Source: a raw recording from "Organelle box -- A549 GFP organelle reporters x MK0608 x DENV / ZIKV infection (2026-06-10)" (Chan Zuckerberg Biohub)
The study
Live human lung adenocarcinoma A549 cells carry one GFP organelle marker and one mCherry virus reporter. Wells are uninfected or infected, with MK-0608 (an inhibitor of viral genome replication, 30 µM here) or its solvent DMSO. The G3BP1 set compares Zika-infected and uninfected wells, each with drug or vehicle.

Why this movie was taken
It is the Zika virus plus DMSO condition, without antiviral. Top left: GFP-G3BP1, a stress granule marker (archive's maximum projection, perhaps not the whole cell depth). Top right: label-free phase, one plane. Bottom left: mCherry pAL17, a ZIKV translocation sensor; from general knowledge, such sensors are ER-anchored and move into the nucleus when cut by the viral protease. Bottom right: merge, GFP green, mCherry magenta. Spinning-disk confocal, 0.352 µm per pixel. Only 4 frames, at 0, 6, 12 and 18 h after the first; filming began a few hours after virus was added (exact delay and dose not given). Cells can move, divide or detach unseen between frames. Fixed contrast, gamma 0.7, bright parts may saturate; no bleaching, drift or focus correction. Fields of a well may overlap and are not independent replicates.

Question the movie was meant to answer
Do the distributions of G3BP1 and the Zika sensor, and the cells' appearance, change over 18 h in this well, and if so when and in which cells?

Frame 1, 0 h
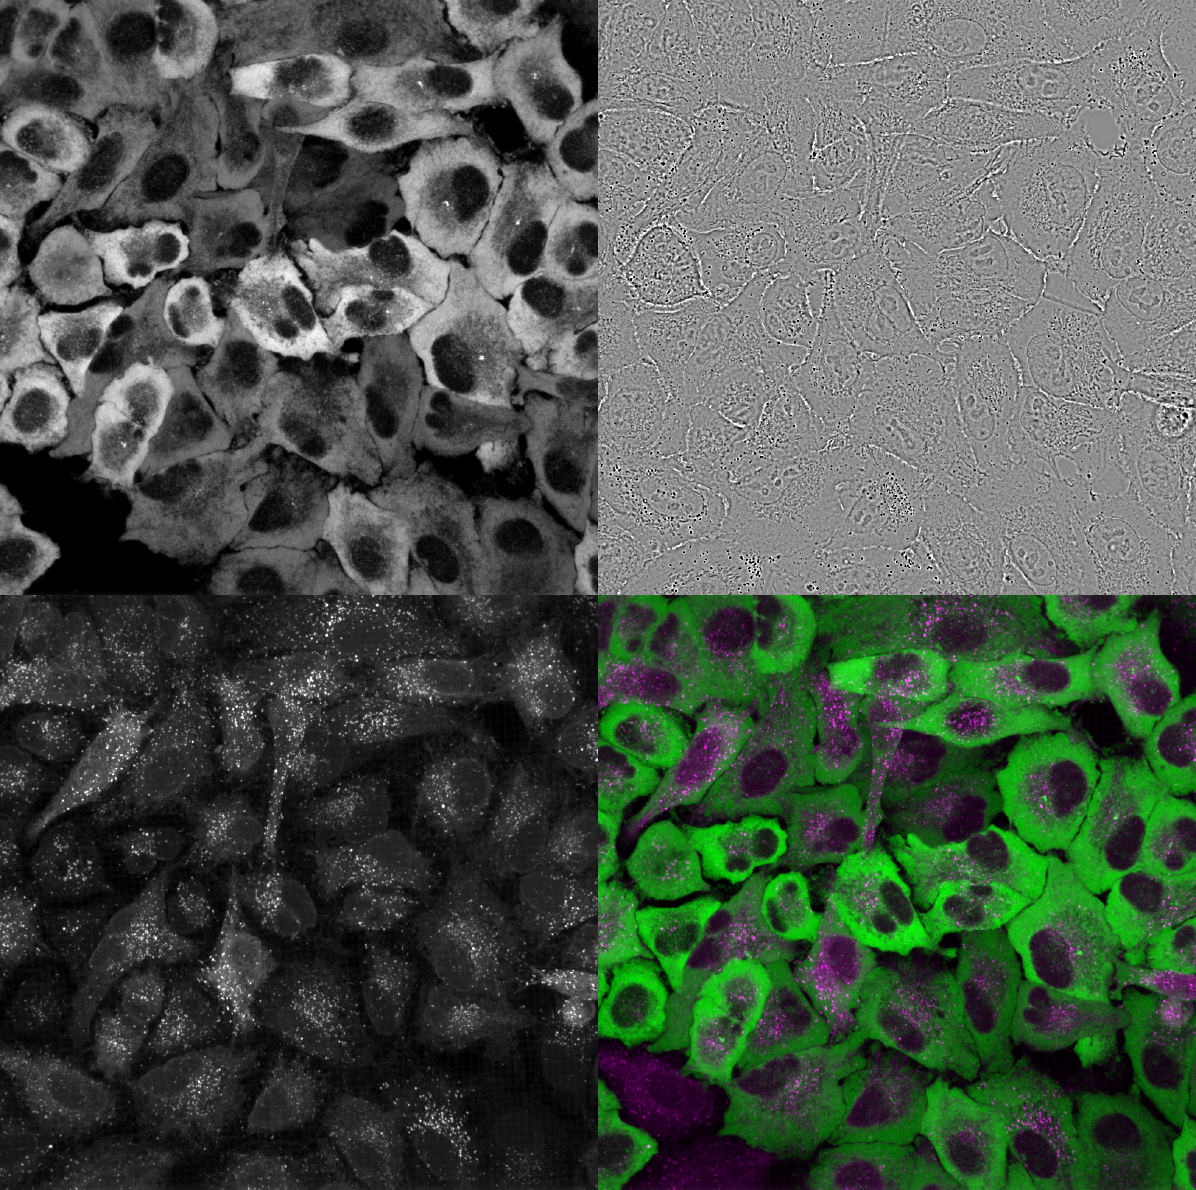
These A549 lung epithelial cells are probably still at an early stage of Zika infection, with no clear stress granule response or sensor release. G3BP1 is an RNA-binding protein that normally stays dissolved in the cytosol; when translation stalls, it condenses with untranslated mRNA into stress granules. In other work, flaviviruses often suppress these granules, so infection need not produce them. Zika copies its RNA on remodelled ER, where its NS2B-NS3 protease cuts the viral polyprotein. The sensor presumably exploits that cut, freeing mCherry from the ER to enter the nucleus. With only DMSO present, replication is unchecked.

GFP-G3BP1 now fills the cytoplasm smoothly and is excluded from nuclei. Its level varies widely between cells, and those in the apparent gap at lower left carry sensor but almost no GFP. A few cells hold one or several bright G3BP1 specks, as uninfected cells of this set also do. The sensor lies in dim cytoplasm and many puncta, often beside the nucleus; these may be lysosomes holding acid-resistant mCherry, and uninfected cells have them too, so they do not report cleavage. A few nuclei are modestly brighter than their cytoplasm, but so are some in uninfected cells. Several nuclei are indented or lobed, another trait shared with uninfected cells. Most cells are flat and spread, with visible nucleoli. One at the right edge is rounded, and one near the left edge is raised and lacks a clear G3BP1-free nucleus, so it may be dividing. Infection of individual cells cannot yet be judged.

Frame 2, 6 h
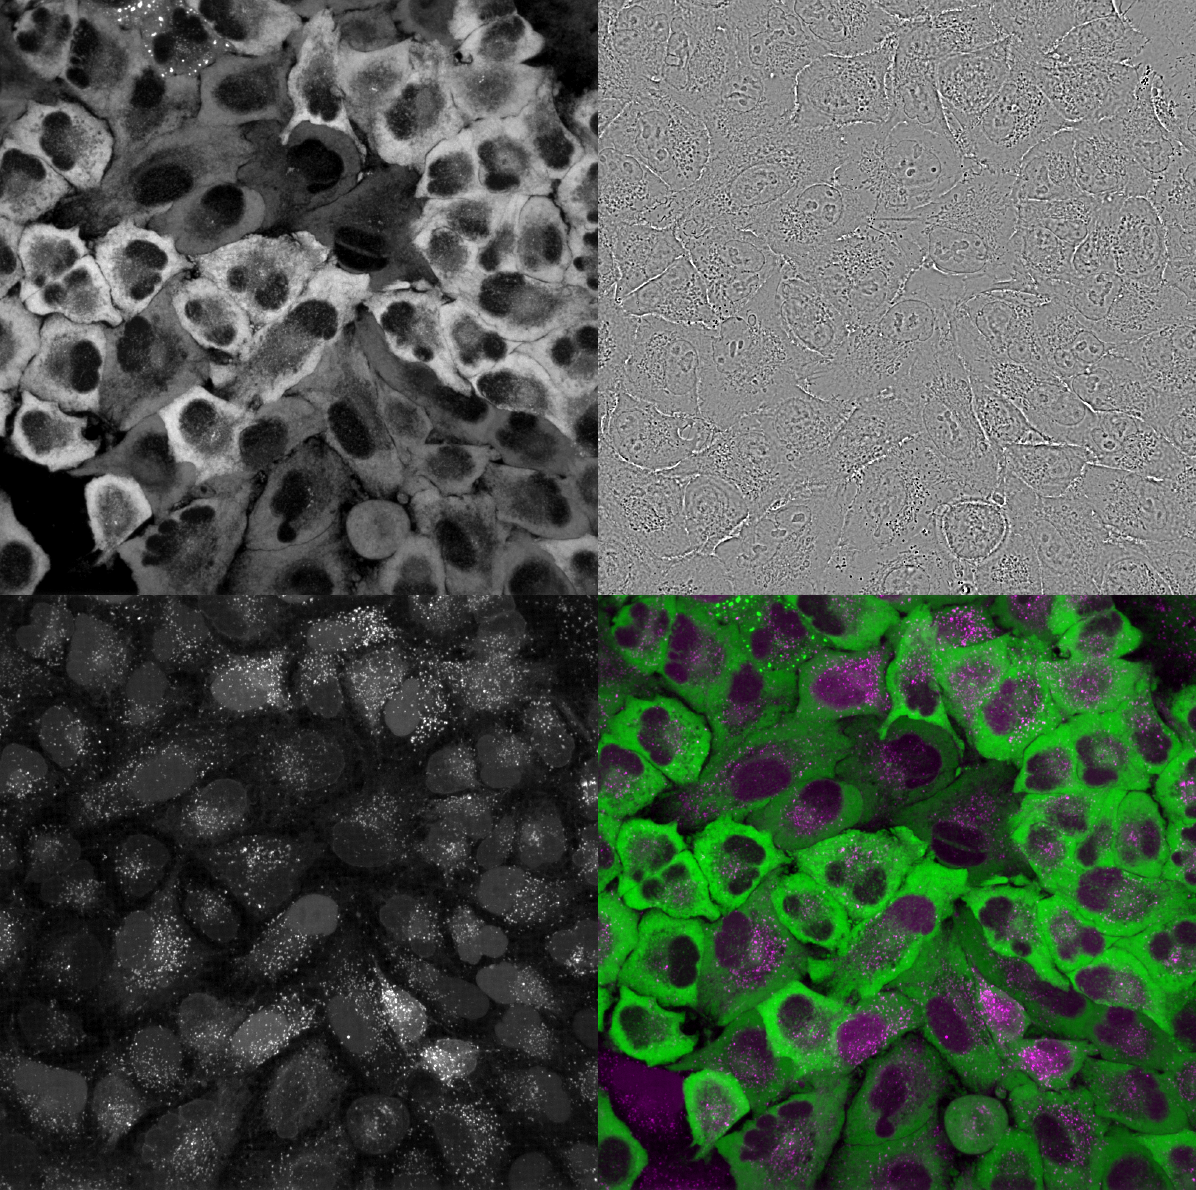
Zika protease has probably become active in many cells: the sensor now fills numerous nuclei smoothly, brighter than the surrounding cytoplasm, as expected if NS2B-NS3 cuts it from the ER and it is imported. The typical nucleus-to-cytoplasm ratio has risen from about 1.3 to 1.8, while in uninfected cells it stays near 1 over the same hours, so the shift fits infection. The response is uneven, with some nuclei strongly filled and others dim, probably because infection is not synchronous. The perinuclear puncta persist, so they remain a poor readout of cleavage.

Many cells have indented or lobed nuclei curved around a zone where G3BP1 is dimmer and grainy. This is no more common than at 0 h, and uninfected A549 cells of this set show it too, so it probably reflects ordinary nuclear shape and the organelle-rich region beside the nucleus. It may also hide early replication compartments on the ER, but neither marker can identify them.

G3BP1 stays diffuse in almost every cell. One cell at the top edge holds many bright granules, probably stress granules, so condensation is possible but rare. A rounded cell near the bottom, without a clear G3BP1-free nucleus, may be in mitosis; death is less likely but not excluded.

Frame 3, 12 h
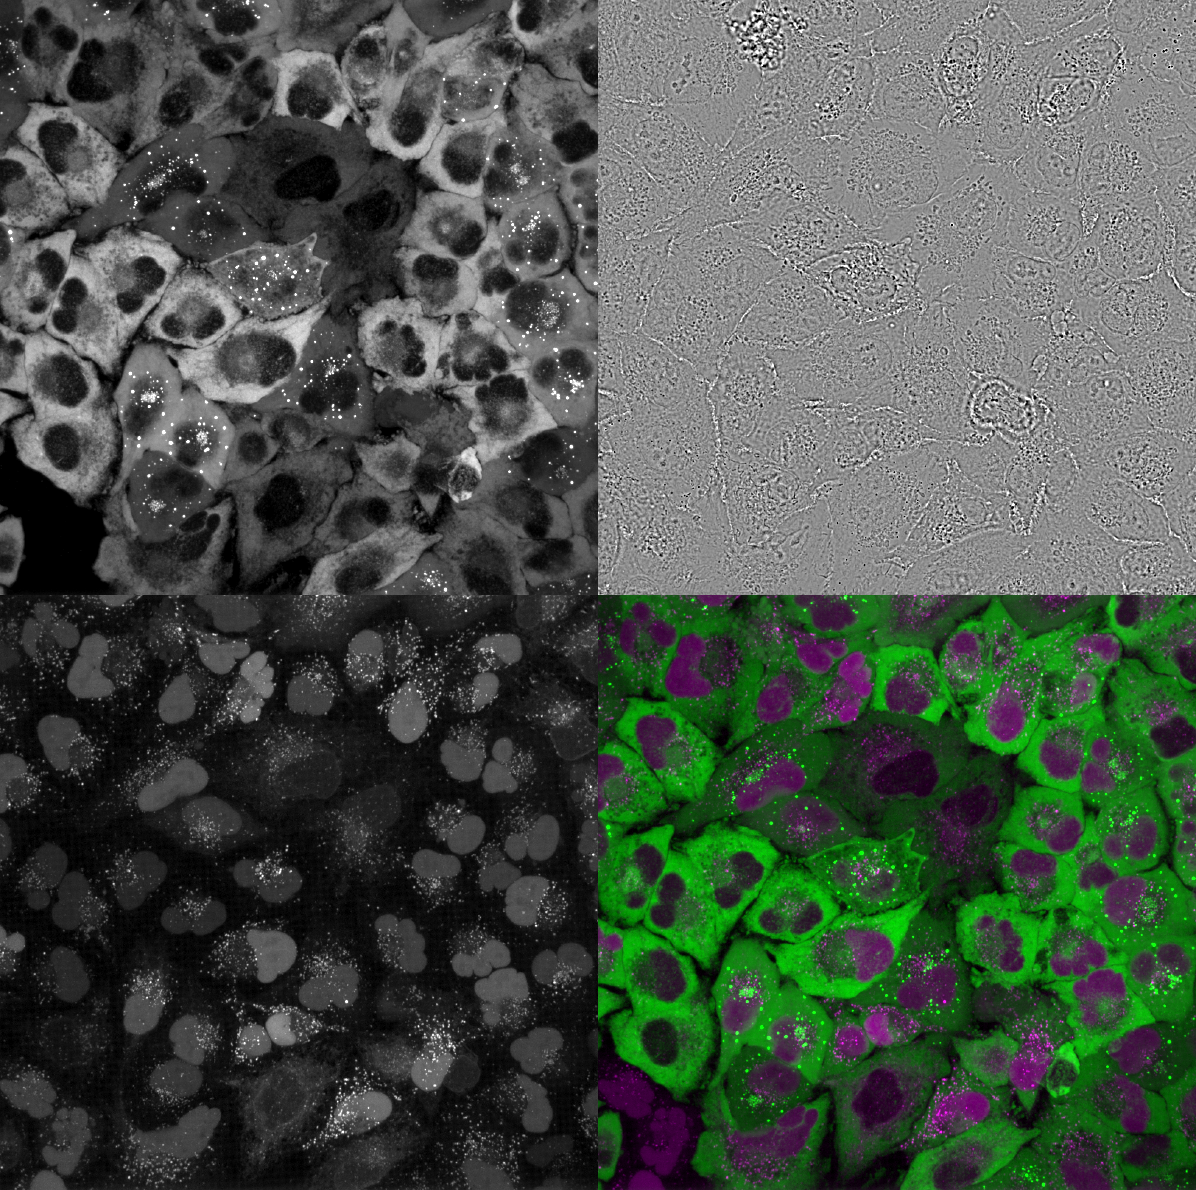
Many infected cells are now condensing G3BP1. At 6 h only the cell at the top edge clearly did so; now roughly 18 hold round granules through the cytoplasm, often with a tighter cluster beside the nucleus. Viral double-stranded RNA probably activates PKR, stalling translation and forming stress granules; ER stress acting through PERK could stall it too, since Zika activates both PERK and eIF2α phosphorylation in A549 cells (PMC13288479). RNase L is another possibility: wild-type A549 cells given synthetic double-stranded RNA made only small, round RNase L-dependent G3BP1 bodies (PMC7008361), and this marker cannot separate the two.

Sensor release is now widespread, filling most nuclei. Many of these cells, including ones with lobed nuclei, still keep G3BP1 diffuse, so protease activity alone does not trigger condensation. In several of them a discrete, rounded body faintly filled with G3BP1 now sits in the nuclear indentation, sharper than the grainy zone of uninfected cells; it may be a replication compartment or material gathered at the centrosome. A few large, G3BP1-poor cells keep sensor out of smooth nuclei and lack granules; they are probably uninfected or lagging.

Phase shows a blebbed clump, a granule-bearing cell with spiky edges and dense texture, and a few shrunken cells, suggesting some damage and death. The earlier rounded cell's fate is unknown.

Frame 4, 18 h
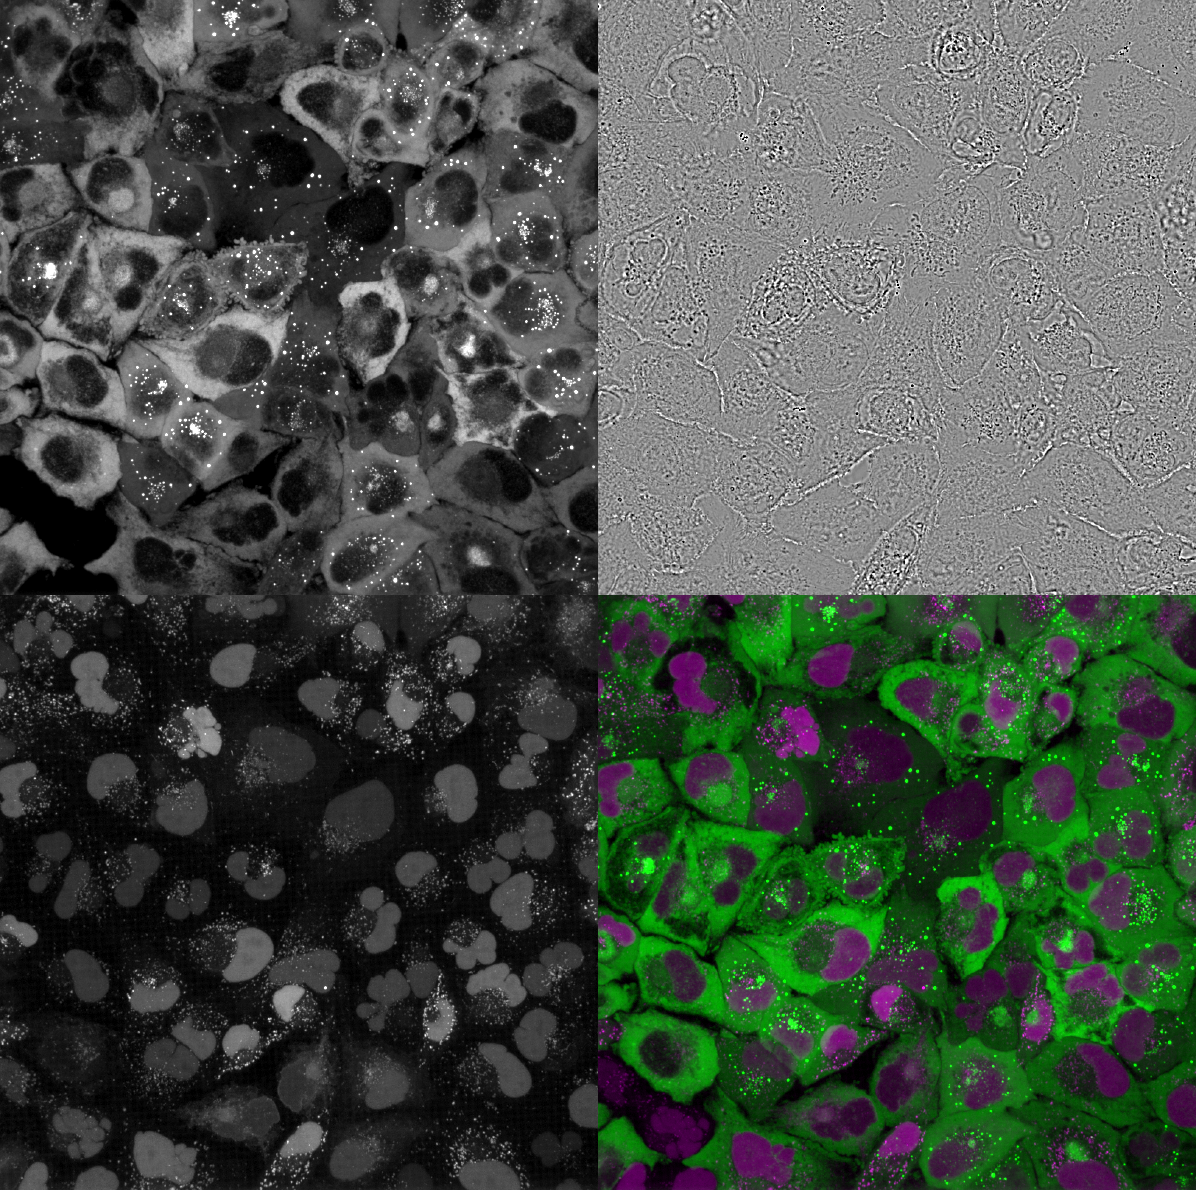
Zika protease activity now shows in most cells here, and G3BP1 condensation has spread to roughly 30 cells, including several in which it was diffuse before. The two large, G3BP1-poor cells that excluded sensor at 12 h now have sensor-filled nuclei and scattered granules, so they were either lagging or newly infected. A cell beside the gap keeps diffuse G3BP1 and a sensor-poor nucleus, but it carries so little sensor that infection cannot be ruled out. Several cells with granules at 12 h still hold them, suggesting a sustained response, though granules could dissolve and re-form between frames.

Some cells show a second pattern: G3BP1 gathers in a compact mass beside the nucleus, brighter than the faint rounded bodies of 12 h. Its identity is open. G3BP1 overlapped Zika double-stranded RNA in Huh7 cells (PMC6613768) but was not enriched at replication organelles in A549 cells (PMC10830107). Clustered stress granules are an alternative, as is an aggresome-like centre, which Zika induces at the centrosome of A549 cells (PMC13288479). Other cells with lobed nuclei keep G3BP1 diffuse.

Two neighbouring granule-bearing cells now have frilled edges and dense texture in phase, where one did at 12 h, probably cytopathic stress. One cell near the top edge has large spaces around its nucleus that lack both G3BP1 and sensor, probably vacuoles. The shrunken cell and the large blebbed clump have gone, perhaps detached, but small rounded or blebbed cells appear elsewhere. Most of the layer survives.

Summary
Zika virus copies its RNA on remodelled ER, where its protease also cuts the viral polyprotein. The sensor presumably reports that cutting by releasing mCherry into the nucleus. G3BP1 normally stays dissolved in the cytosol and condenses with untranslated mRNA when translation stalls. At 0 h almost all cells had diffuse G3BP1, and nuclei were no richer in sensor than some in uninfected cells. By 6 h sensor filled many nuclei, unevenly between cells, and only one cell held many granules. By 12 h sensor filled most nuclei and roughly 18 cells held granules, probably through PKR or PERK, although RNase L-dependent bodies remain possible. Several other cells then had a faint, rounded G3BP1 body beside the nucleus. By 18 h roughly 30 cells held granules, including two without sensor release at 12 h, and some cells held a bright, compact G3BP1 mass beside the nucleus. A few cells looked shrunken, frilled or vacuolated, but most of the layer survived.

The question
Yes, for this well. Sensor enters many nuclei between 0 and 6 h and most by 12 h, while G3BP1 condenses in many cells between 6 and 12 h and in more by 18 h. Individual cells differ: some with sensor-filled nuclei keep G3BP1 diffuse, and a few still have sensor-poor nuclei at 18 h. Signs of damage appear at 12 and 18 h. Lobed nuclei are present from the start. In the uninfected fields checked, with vehicle or drug, neither distribution changed over 18 h. In two Zika fields with MK-0608, sensor entry was later and weaker and only a few cells formed granules. Both changes therefore fit Zika infection and mostly need genome replication, though these are few fields and wells. Six-hour gaps prevent exact onset times and secure tracking of most cells.

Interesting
1. Across the population, sensor release precedes G3BP1 condensation, and many sensor-positive cells never visibly condense it. Condensation may need a threshold of double-stranded RNA or ER stress, or the virus may suppress it in some cells. The population order is fairly certain; the cause is not. Imaging every 10–15 minutes in PKR-, PERK- and RNase L-knockout cells, then probing for long intact mRNAs, which RNase L-dependent bodies lack (PMC7008361), would separate the granule types.

2. G3BP1 forms a compact juxtanuclear mass in several cells at 18 h, after fainter rounded bodies appear there at 12 h. It may be binding viral RNA, clustering as granules, or collecting in an aggresome-like centre (PMC13288479); published work disagrees on whether G3BP1 joins Zika replication sites (PMC6613768, PMC10830107). The mass is clear, its identity uncertain. Staining for double-stranded RNA, NS3, SEC61B and vimentin, and photobleaching recovery, would test this.

3. Lobed nuclei are a weak sign of infection in these cells. They occur at 0 h and in uninfected wells; by a rough shape measure, irregular nuclei rise only from about 38% to 49% over 18 h here, against a steady quarter or so in uninfected fields. Growing ER compartments may deepen the indentation in some cells. My confidence in that link is low. Three-dimensional imaging with ER and lamin markers, following single cells with and without MK-0608, would test it.

